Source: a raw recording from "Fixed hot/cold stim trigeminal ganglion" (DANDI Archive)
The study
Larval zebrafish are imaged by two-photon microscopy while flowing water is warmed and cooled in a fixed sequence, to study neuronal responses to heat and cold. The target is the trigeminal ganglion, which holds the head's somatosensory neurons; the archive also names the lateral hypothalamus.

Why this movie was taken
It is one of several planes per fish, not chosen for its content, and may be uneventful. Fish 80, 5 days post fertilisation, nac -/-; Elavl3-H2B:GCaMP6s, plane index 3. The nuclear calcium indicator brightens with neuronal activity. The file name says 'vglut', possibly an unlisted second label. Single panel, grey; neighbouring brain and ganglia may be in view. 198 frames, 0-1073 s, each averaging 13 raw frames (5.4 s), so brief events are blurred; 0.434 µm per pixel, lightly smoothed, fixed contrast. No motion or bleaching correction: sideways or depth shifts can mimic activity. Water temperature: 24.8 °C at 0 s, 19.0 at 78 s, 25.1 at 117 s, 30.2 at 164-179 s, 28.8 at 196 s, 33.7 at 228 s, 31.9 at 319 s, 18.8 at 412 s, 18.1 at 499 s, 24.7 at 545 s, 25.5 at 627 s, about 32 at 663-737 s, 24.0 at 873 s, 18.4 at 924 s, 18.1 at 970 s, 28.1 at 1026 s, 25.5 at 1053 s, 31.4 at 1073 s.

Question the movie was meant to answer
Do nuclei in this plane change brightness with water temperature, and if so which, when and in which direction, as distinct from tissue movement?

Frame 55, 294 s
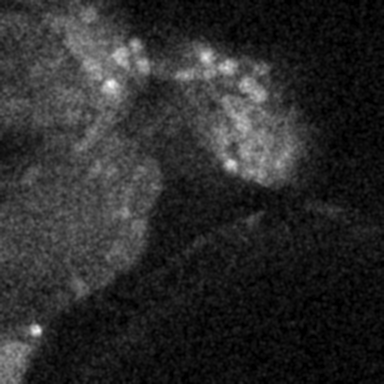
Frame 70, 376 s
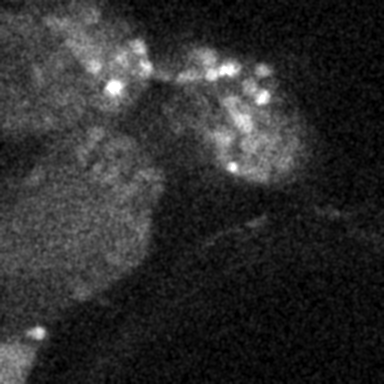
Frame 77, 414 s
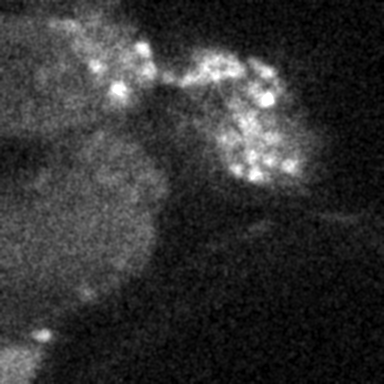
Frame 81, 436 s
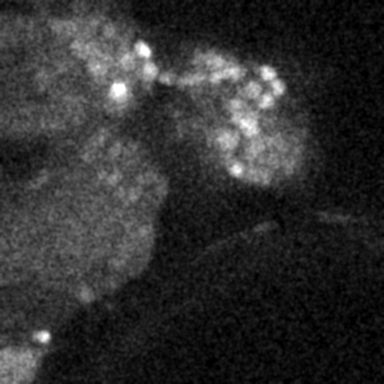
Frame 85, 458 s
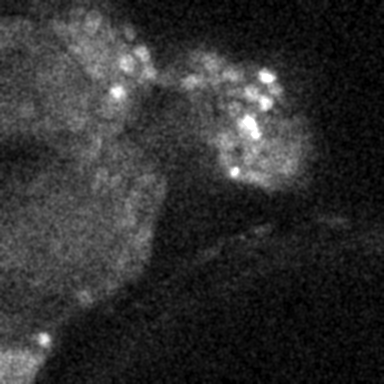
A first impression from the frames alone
Cold recruits arm neurons in spatial order, from the rim end toward the brain. Seen: at 332 s, early in cooling, the rim-end arm nucleus is bright. By 365-376 s its neighbour on the brain side joins, by 398 s nuclei further in are brightest, and by 414-425 s the row reaches the bridge to the brain, near 18.8 °C. In the second cycle the rim-end nucleus is bright at 795-806 s (about 26 °C), the next ones at 888-915 s, and a thin row extends toward the brain at 926 s (18.4 °C). Inference: the neurons may have staggered thresholds laid out along the ganglion, so that position encodes how cold the water is. A tilted tissue drifting through the focal plane could produce the same sweep.

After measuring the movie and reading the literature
Cold-active ganglion cells lack a repeatable spatial order
Some cells in a young fish's head sensory ganglion light up as the water cools, but no repeatable outside-to-inside order was found in two coolings, in another plane of the same fish or in a second fish; only three neighbouring cells showed it clearly, in one cooling, and a weak order cannot be excluded.

The claim is that cooling recruits neurons along the ganglion's arm from the outer rim toward the brain, so that position might encode cold. A decisive test needs a calcium-independent label and depth imaging, which this recording lacks; what follows uses proxies.

Some of the brightening is more than focus change. The tissue shifts with temperature (r=0.87), but the first frames show apparently the same depth as near 400 s, at 24.8 C, and there A3, A2 and D are less than half as bright as in the cold. Matching frames by brain texture, 6 of 10 discs are still at least 1.5 times brighter in some cooling stretch. The bridge cell, where the sweep is said to arrive, is not (at most 1.24). The deepest matches rest on only two frames.

The spatial order holds for three neighbours in the first cooling: A2 at 31.9 C, A3 at 26.6 C, bridge at 23.0 C. It fails for the rest: the outermost nucleus comes last, at 18.7 C. Counting pairs of clear responders, the rim-side cell led in 10 of 21 in the first cooling and 17 of 25 in the second, which leans the reader's way but is within chance (p 0.16). The 'rim-end' cell of the two coolings is not the same nucleus.

Another plane of this fish gave 5 of 18 and 11 of 18; a second fish gave 19 of 34 and 9 of 34. None of six long cooling legs shows the order. Simulated gradients would be caught in 57-87% of runs per leg, so a strong, general gradient is unlikely but a weak one is not excluded.

The last step, when the row toward the brain lights near 414 s, falls on the largest tissue jump of the movie. At the second largest, 844 s, with water near 24.7 C and changing slowly, body nuclei, the inner nucleus and the outermost nucleus also brighten. A twitch exciting touch-sensitive cells is a natural inference from two coincidences; behaviour was not recorded.

One result goes beyond a simple null. With a low threshold, cells keep a similar onset rank between coolings (rho 0.88, 0.80, 0.75), but this disappears or weakens at higher thresholds. Also, 8 of 8 testable nuclei in fish 79 and 5 of 7 here dip between two cooling ramps, compatible with sensitivity to cooling itself. Neither is spatial.

The record reports no such result and no source paper was found. The ordinary reading, about 75% likely, is intermingled cooling-sensitive neurons of mixed sensitivity, with focus drift and a movement burst completing the look of a sweep.

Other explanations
1. Position-encoded cold threshold. For: A2, A3, bridge in cooling 1; cooling 2 leans rim-first. Against: rim E last in cooling 1; 0 of 6 long legs significant; no repeat in the other plane or fish. About 5%.
2. Pure depth sweep of tilted tissue. For: sideways shift follows temperature, r=0.87; focus proxy PC1 correlates -0.60 to -0.70 with A2, A3 and bridge; the bridge almost vanishes after focus matching. Against: frames 1-2 (PC1 -42, -30) look like the same plane at 24.8 C, yet A3 is 32 against 84 at f66-76, A2 36 against 89, D 42 against 95. About 13% as main cause.
3. Movement-driven burst as the whole event. For: root row and E rise at f77-78. Against: A2, D and A3 rise well before. Two coincidences only, no behaviour recorded. About 7% as main cause.

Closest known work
Nearest opened: PMC3198387 (passages), voltage-dye imaging of rat trigeminal ganglion with localized, stimulus-specific patterns after nasal chemicals, which its authors attribute to somatotopy plus receptor expression. Same: spatial pattern of activity within the ganglion. Differs: rat, chemicals, no temperature ramp, no threshold gradient. What would be new is a cold-threshold gradient by position, and that part is not supported here, so nothing new is left.
PMC13588332 (passages): in vivo calcium imaging of cold responses in mouse dorsal root ganglion; the passages read give no spatial recruitment order.
PMC12151342 (opened): zebrafish temperature processing; my terms (trigeminal, DANDI, cold) returned only a reference-list passage.
PMC3792369 (abstract only): ten volatile chemicals in rat trigeminal ganglion, onset-latency differences.
From memory, untested: mouse trigeminal imaging with graded recruitment by cooling; heat-responsive trigeminal neurons in larval zebrafish.

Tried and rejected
First registration call failed on a library argument; replaced by windowed cross-correlation. The 30% threshold gave repeatable ranks (0.88 main, 0.80 p 0.01 fish 79, 0.75 p 0.02 plane 1), but several onsets sit at the window start and 50% gives 0.08, 0.01, 0.56. Plane 1 has field shifts up to 39 px around 185-228 s, so its first 44 frames are unusable. Fish 79 also moves (up to 8.8 px per step, at 996 s). Fish 53 was only screened for bright peaks. Discs were placed by eye, so selection is not blind.
Averaging and display: each frame averages 13 raw frames (5.4 s), which cannot create an order tens of seconds long but hides order within the f77-78 burst. Fixed contrast clips A2 and D. Single-plane sampling without motion correction can produce part of a sweep, most plausibly at the bridge. Still-frame excerpts let two different cells pass as one.

